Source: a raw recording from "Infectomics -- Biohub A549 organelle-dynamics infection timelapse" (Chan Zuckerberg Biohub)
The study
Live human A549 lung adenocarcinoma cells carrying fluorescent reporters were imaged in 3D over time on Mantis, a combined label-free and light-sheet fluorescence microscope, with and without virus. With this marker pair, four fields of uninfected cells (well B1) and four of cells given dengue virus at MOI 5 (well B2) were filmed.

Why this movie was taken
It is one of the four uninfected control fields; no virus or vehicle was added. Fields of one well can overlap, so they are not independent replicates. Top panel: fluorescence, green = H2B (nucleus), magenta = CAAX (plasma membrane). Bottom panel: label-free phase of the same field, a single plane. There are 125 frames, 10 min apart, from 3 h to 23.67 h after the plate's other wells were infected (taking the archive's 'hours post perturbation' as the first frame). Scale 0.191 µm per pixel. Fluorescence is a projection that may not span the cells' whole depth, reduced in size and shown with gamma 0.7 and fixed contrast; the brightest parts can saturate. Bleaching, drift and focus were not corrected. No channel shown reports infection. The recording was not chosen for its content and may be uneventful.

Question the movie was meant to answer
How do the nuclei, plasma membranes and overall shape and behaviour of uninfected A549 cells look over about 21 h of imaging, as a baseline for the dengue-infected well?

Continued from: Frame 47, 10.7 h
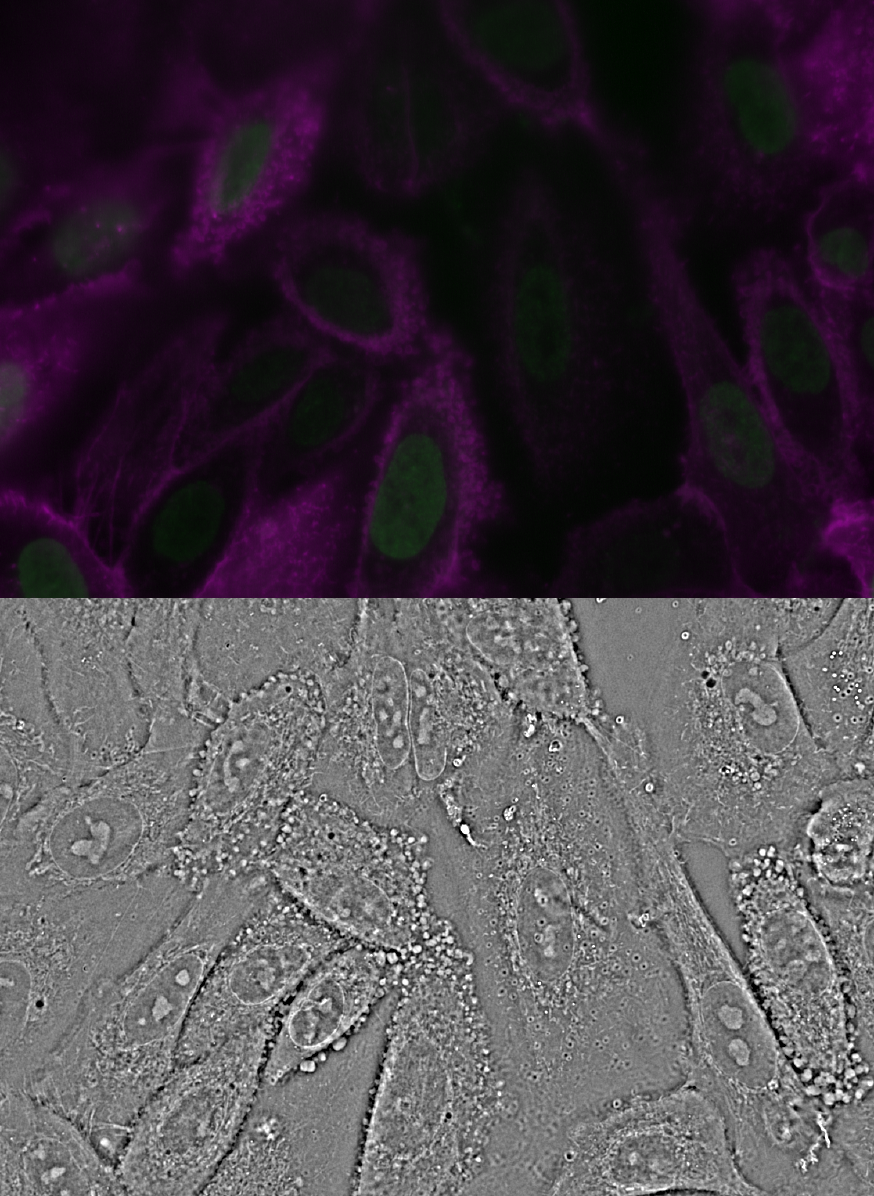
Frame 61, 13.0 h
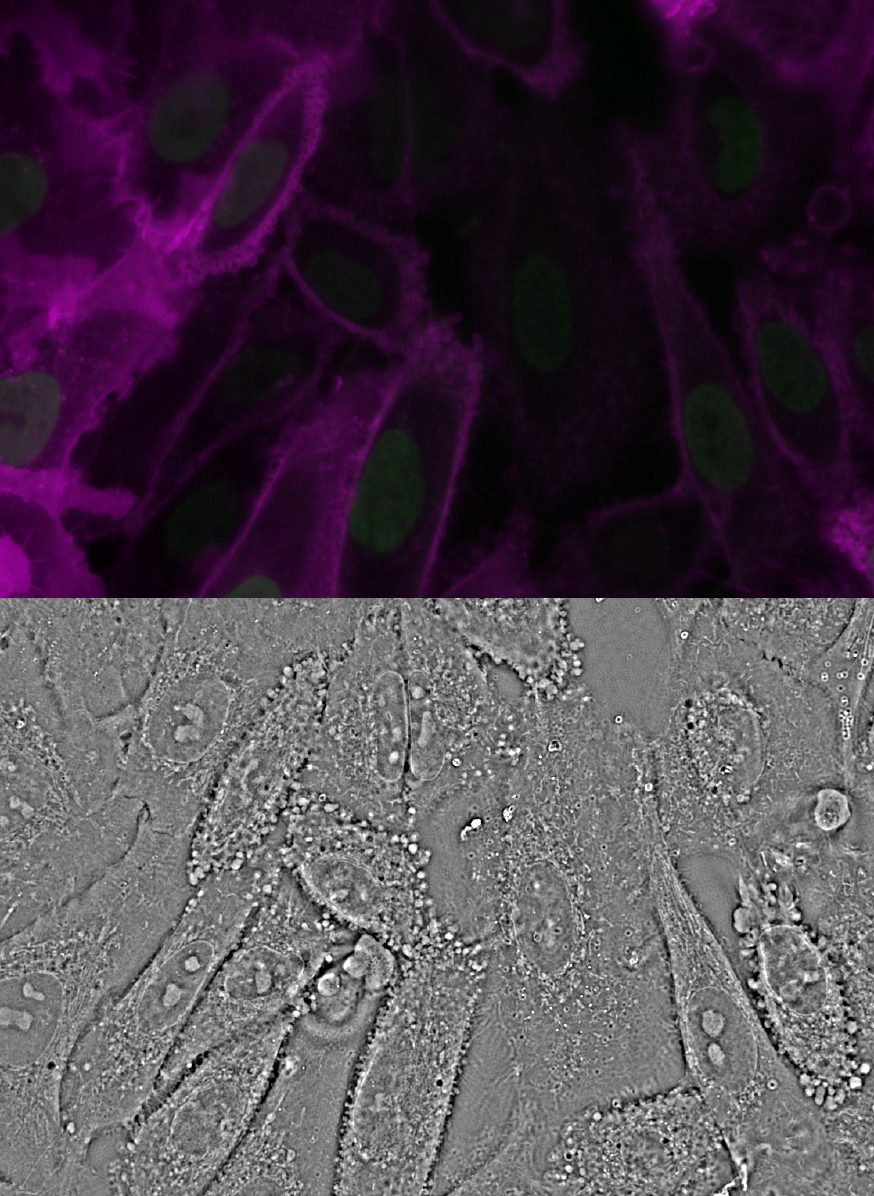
A small cell in the central cluster, beside the wedge-shaped cell, is dying in this uninfected well; it is one of the two that held the lower paired nuclei. It still has a clear nucleus and nucleoli at 10.7 h, shortens and blebs by 11.0 h, and is round with larger protrusions by 11.5 h. Its H2B area falls by about half, from roughly 105 to 55 µm² by 11.7 h, and by 13.0 h phase shows a cluster of round bodies with no distinct nucleus. This sequence resembles apoptosis, probably driven by actomyosin contraction, but no caspase reporter confirms it.

The rounded cell at the right edge does not visibly divide. Its H2B nucleus shrinks and fades in place between 10.7 and 11.2 h while its body is still in view, and by 12.0 h a CAAX-lined sphere without detectable H2B remains there. This favours death over mitosis, although the nucleus could also have risen out of focus.

The CAAX-bright follower advances through the bare slit toward the dying cell, its nucleus entering view by about 12 h. Another nucleus migrates behind the beaded upper-left spindle. Beading also spreads to the lower-right cell. The sudden left-side CAAX brightening at 13.0 h, with dimmer H2B, probably reflects a focal shift exposing lamellae.

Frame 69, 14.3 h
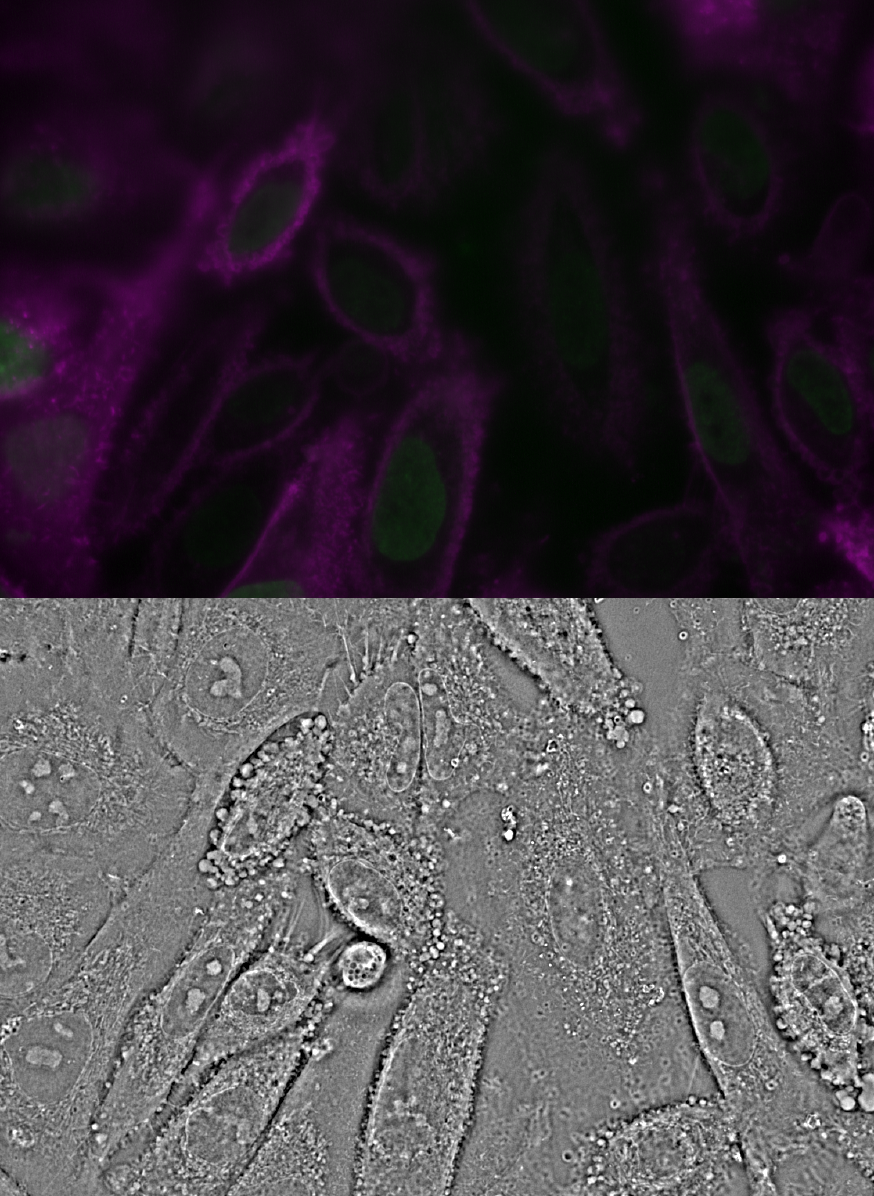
The dying cell is finishing its breakdown. Its cluster of rounded bodies becomes a sphere with one side lobe by 13.8 h, then a single compact sphere with a faint CAAX rim and no detectable H2B by 14.3 h. Short straight strands beside it, at a neighbour's edge, are probably retraction fibres. No neighbour visibly engulfs it.

The beaded upper-left spindle shortens abruptly between 13.7 and 13.8 h into an oval with larger blebs, probably through loss of end adhesions and cortical contraction. The upper-right cell also gains a compact, beaded outline as its indented nucleus becomes oval. Both nuclei stay uncondensed, so contraction alone does not mean death. At the right edge, an elongated body now occupies the small sphere's place; debris, a detaching cell or a respreading one remain possible.

Another H2B-positive nucleus enters from the left by 13.8 h, so migration continues. Lamellae that sharpen at 13.8 h and blur by 14.3 h reflect focus, not withdrawal.

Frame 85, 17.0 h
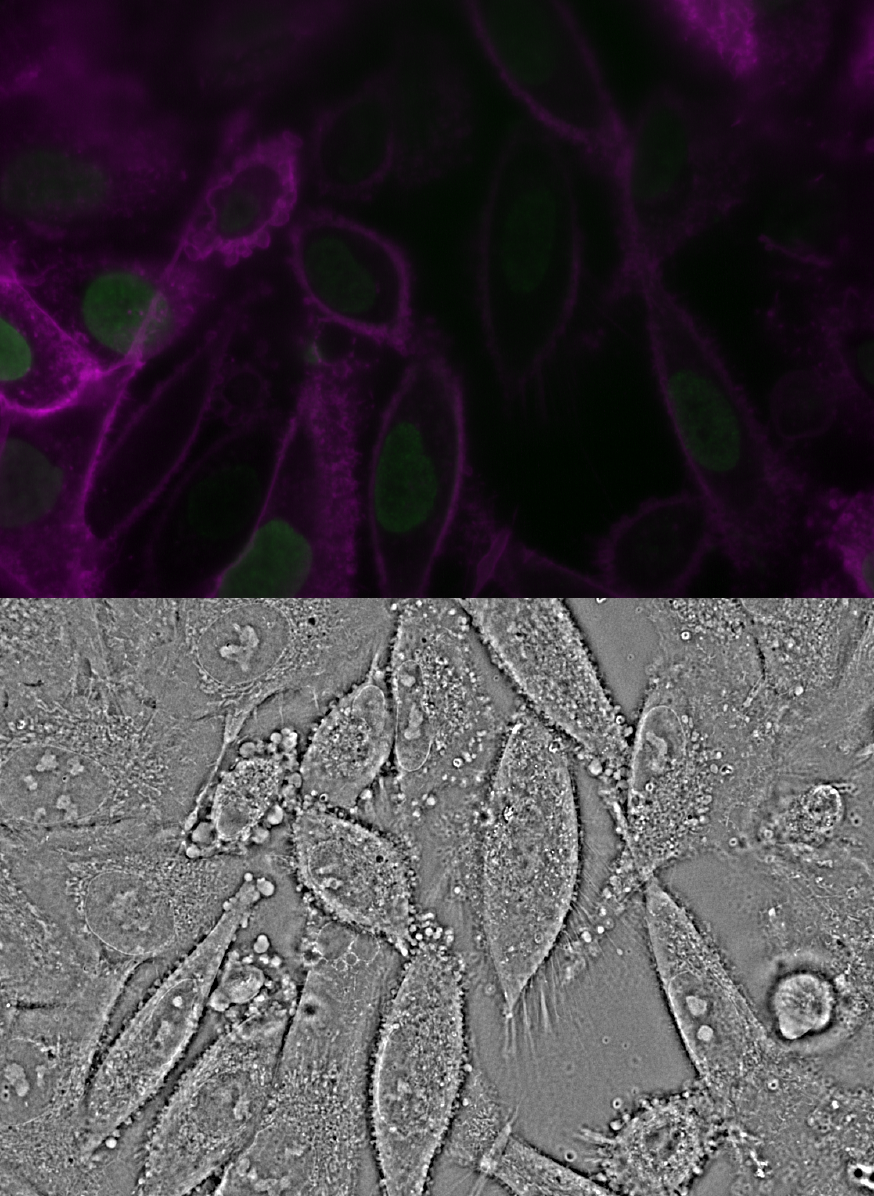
Cell death is spreading in this uninfected field. The cell beside the earlier dead sphere rounds by 15.2 h, blebs by 15.7 h and is a cluster of round bodies by 17.0 h, its H2B nucleus no longer distinct. The beaded cell at the right blebs strongly from 15.2 h as its nucleus shrinks, then becomes a compact sphere without clear H2B. Both sequences resemble apoptosis; imaging or culture stress is possible, but neither is tested here.

The first dead sphere swells from about 7 to 11 µm between 15.2 and 16.3 h, then collapses at 16.7–16.8 h, probably as its membrane fails. A compact H2B-positive fragment is left at the tip of the CAAX-bright follower, where CAAX-lined vacuoles now open. They may be engulfing debris, but uptake is not shown.

The upper-left cell's blebs now show as hollow, CAAX-lined pouches, confirming that its beads are membrane blebs, probably cortex detachment under pressure. Its nucleus has shrunk, so it may be dying too. In contrast, the upper-right cell flattens and respreads, showing that compaction can reverse.

The broad cell with the elongated nucleus retracts within an hour of 16.2 h into a spindle with straight retraction fibres, its nucleus intact. From the left, two H2B-bright cells keep migrating in behind a CAAX-bright edge.

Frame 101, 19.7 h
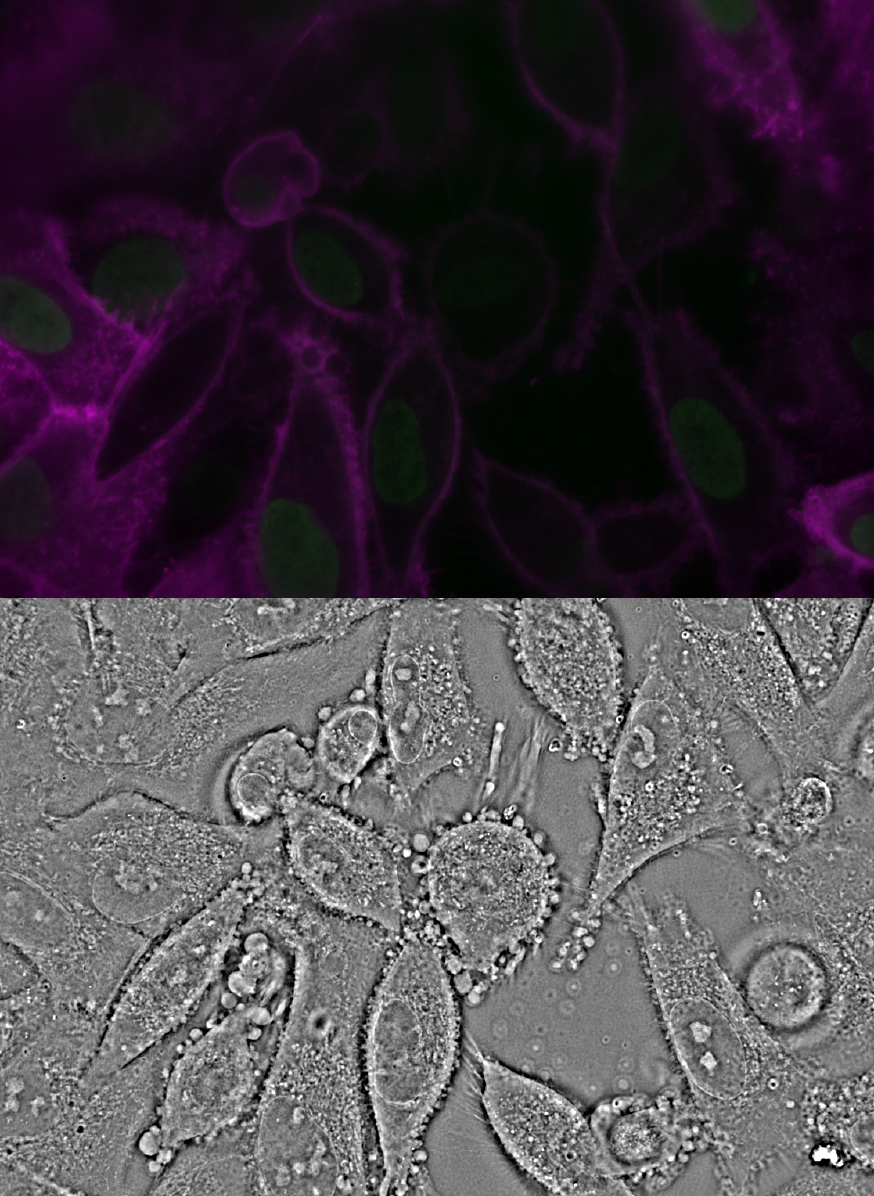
The central cells are still contracting, and at least three more are now compacting in this uninfected field. The spindle with the elongated nucleus shortens steadily into a blebbing disc by 18.8–19.7 h, leaving straight retraction fibres behind it. Its nucleus is faint but stays a smooth oval with no condensed chromosomes, while its H2B area falls from about 190 µm² at 18.3 h to 125 µm² at 19.7 h. This argues against mitosis and favours detachment or early death. The small cell above the cluster shrinks, and the lower-right cell pulls into a small blebbing ball.

The upper-left cell's many blebs merge into fewer, larger ones by 18.8 h. By 19.7 h it is a smooth, ballooned body with a small H2B nucleus, which strengthens the case for death. The dead cell at the right puts out large lobes again at 17.2–17.5 h, loses them by 18.3 h and becomes a larger, smoother sphere; both probably show swelling after membrane failure (secondary necrosis), though permeability was not tested.

At the follower's tip, the H2B fragment is brightest at 17.2–17.3 h and lost by 18.0 h, but the CAAX-lined vacuoles persist, so they outlast the debris. The other cells at the left stay flat with uncondensed nuclei, and the CAAX-bright one advances and sends spikes over its neighbour. The damage is therefore uneven across the field.

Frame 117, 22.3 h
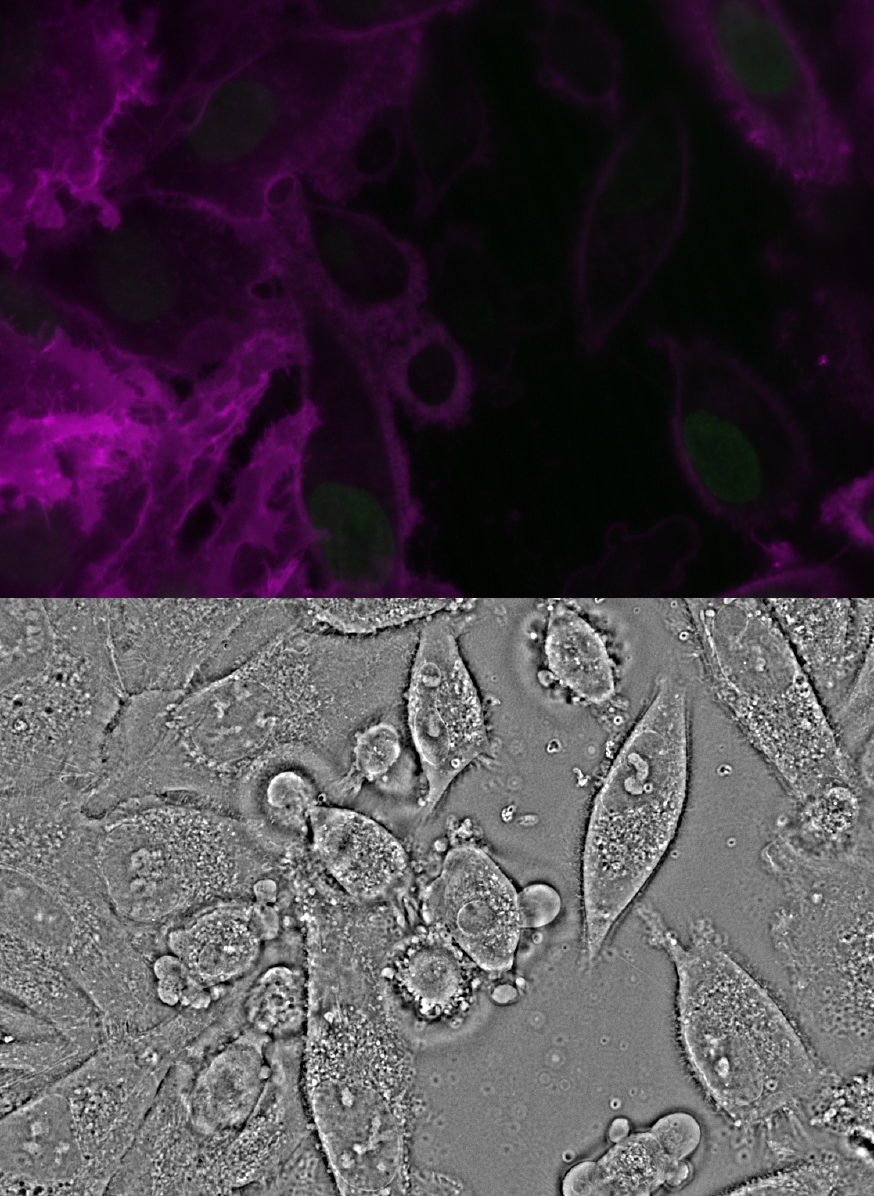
Contraction now ends in abrupt detachment and probably death for more of these uninfected central cells. The wedge-shaped cell, by now a spindle below the blebbing disc, collapses between 19.8 and 20.0 h into a beaded ball. Its H2B area drops from about 170 to 77 µm², then to 27 µm² by 20.3 h, and by 20.5 h H2B is undetectable. Such speed suggests adhesion release followed by actomyosin recoil; apoptosis is likely, though the ball may also have risen out of focus. The elongated cell that never showed H2B rounds and blebs between 20.3 and 20.5 h, leaving straight CAAX retraction fibres. The lower-right pair becomes a blebbing cluster by 20.2 h, then a few large lobes.

The disc shrinks without dividing and its many beads give way to fewer, larger blebs. The ballooned upper-left body rounds into a CAAX-lined sphere with only faint H2B by 21.8 h, and the nucleus of the cell attached to it begins to shrink, from about 120 to 83 µm² by 22.2 h. The smooth sphere at the right is gone by 21.5 h, probably detached. The upper-right cell, respread earlier, contracts again into a spindle by 21.3 h.

At the left, flat, CAAX-bright cells keep extending lamellae toward the vacated spaces. Their sudden brightening at 22.3 h, with dimmer nuclei, is mostly a focal shift.

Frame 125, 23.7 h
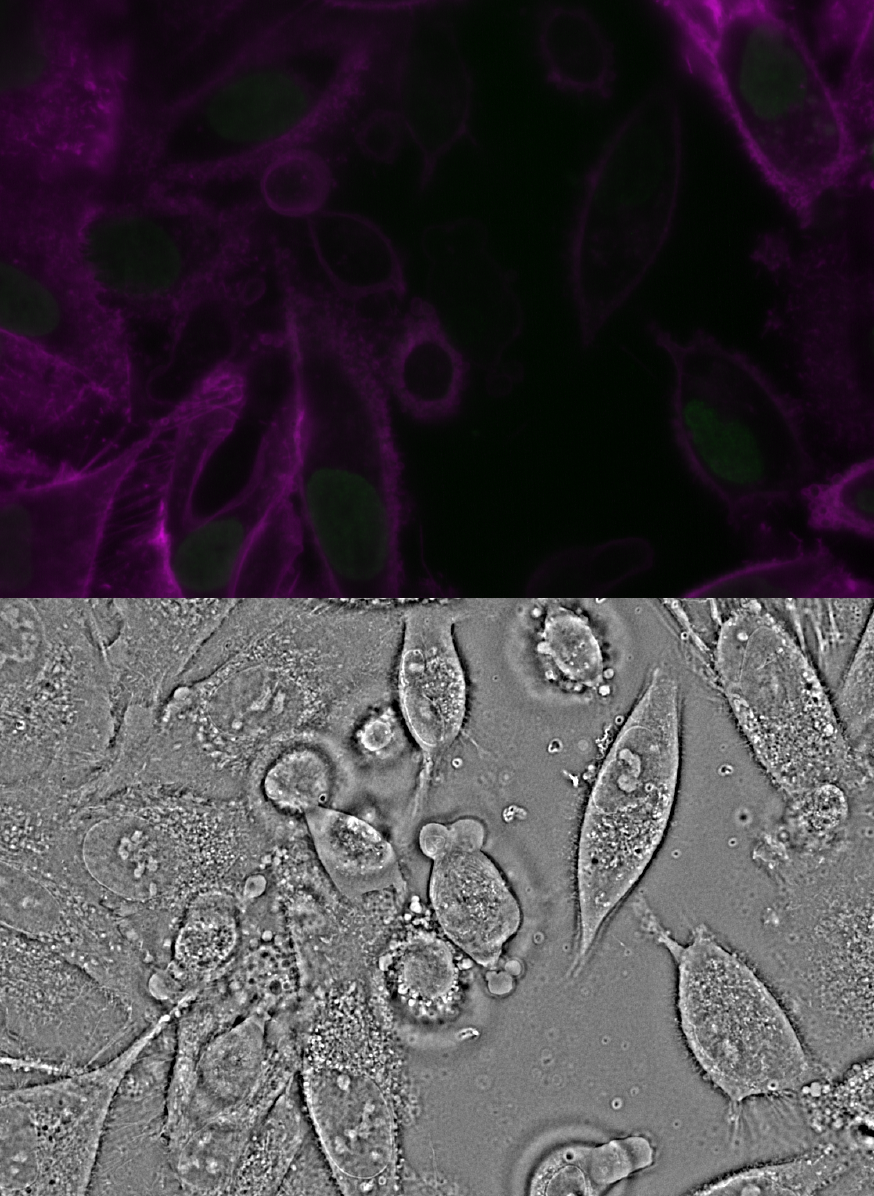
The contracted central cells in this uninfected field are still changing shape, so at least some are not yet inert. The former blebbing disc, now the large cell beside the beaded ball, swells and withdraws rounded blebs at different points around its margin, suggesting an actomyosin cortex that still contracts and heals. The beaded ball, the former wedge-shaped cell, stays undivided, and the small ball above becomes more compact.

Next to the cluster, the CAAX-lined sphere that enlarges is what remains of the ballooned upper-left cell, so it is probably still swelling after death. The separate cell attached to it now seems to die: its body shrinks, its H2B nucleus contracts from about 63 µm² at 22.5 h to 40 µm² at 23.0 h, and no H2B is detected from 23.3 h. The cell with two large nucleoli is changing too, its nucleus shrinking from about 190 to 150 µm² and gaining a lobe, perhaps early damage.

The flat cells at the lower left now retract too. From 23.0 h, one edge draws into a taut, concave line, and CAAX strands cross the opening behind it, probably retraction fibres. A neighbour's H2B-positive nucleus moves further into view. The left side's loss of CAAX brightness by 22.5 h supports a focal shift at 22.3 h.

The right-hand spindle keeps its shape, and no mitosis is resolved. The baseline therefore ends with extensive contraction, blebbing and probable death without virus, which the dengue comparison must take into account.

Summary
These A549 cells balance actin-driven spreading and adhesion against actomyosin contraction, and here that balance shifts from crawling to collapse. From 3.0 to about 5 h they form a nearly confluent interphase sheet, remaking lamellae and filopodia within ten minutes while most nuclei keep their places. One body translocates at 3.8 h; from 4.2 to 9 h several cells crawl, sliding over neighbours and leaving fine CAAX strands, probably retraction fibres. One left-edge cell rounds at about 5.5 h and respreads by 7.0 h, a possible mitosis. One right-hand cell contracts and beads by 6.0 h, and beading spreads through the resident cells between about 9 and 13 h. CAAX-lined pouches later identify many beads as blebs. A central cell breaks into round bodies at 11–13 h, and others round, bleb or detach from 15 h with shrinking nuclei, resembling apoptosis, sometimes followed by swelling. Cells entering from the left stay flat and motile much longer. By 23.7 h much of the centre is bare, holding spindles, blebbing balls and CAAX-lined spheres; no mitosis was resolved.

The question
The movie answers partly. It clearly shows the early baseline: flat, overlapping cells with smooth or lobed interphase nuclei and active borders (3.0–3.8 h), then migration (6.0 h). It also shows that uninfected cells in this field contract and bleb (13.0 h), and that many round up, detach or probably die (23.7 h). The decline is not peculiar to this field: the well's three other control fields, which may overlap it, also retract, bead and round over the same hours. Those changes therefore cannot by themselves be credited to dengue. Nuclear behaviour is less certain later, because H2B bleaches steeply, to about 10–15% of its 3.2 h level by 5 h, and focus drifts. One resident cell carries no visible H2B at all, so lost H2B signal alone does not prove death. Matched times in both wells, and uninfected cells that were not imaged, are needed.

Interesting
1. Damage may follow light exposure. Long-resident cells bleach and bleb, whereas cells entering from the left are brighter and stay flat, as if less exposed. In other cells strong light reduces motility (PMC8718804) and causes stress rounding with fewer divisions (PMC12738901). Confidence is moderate to low, since expression, focus and local crowding also differ. Imaging neighbouring areas only at the end, or varying laser dose and interval, would test it.

2. No completed division was seen in about 21 h, although A549 cells commonly divide about daily; the one candidate rounded at the field edge at 5.5–7.0 h, before contraction spread. Stress may then have arrested the cycle. Confidence is moderate that division is rare here and low on cause, because few cells were followed and some left. A FUCCI reporter, EdU labelling and p21 or γH2AX staining in imaged and unimaged fields would help.

3. Blebbing lasts hours and is not always terminal: the upper-right cell compacted by 14.3 h, respread by 17.0 h and contracted again into a spindle by 21.3 h. A reversible contractile state may precede commitment to death. Confidence is moderate for reversal and low for mechanism. Caspase and membrane-permeability reporters, with ROCK or caspase inhibitors, could separate the two.

4. Neighbours may clear debris: as a dead sphere collapsed at 16.7–16.8 h, CAAX-lined vacuoles opened at the tip of the cell touching its H2B-positive remnant and lasted beyond the remnant's loss by 18.0 h. Confidence is low, because uptake itself was not seen. A pH-sensitive dye on dying cells would test it.

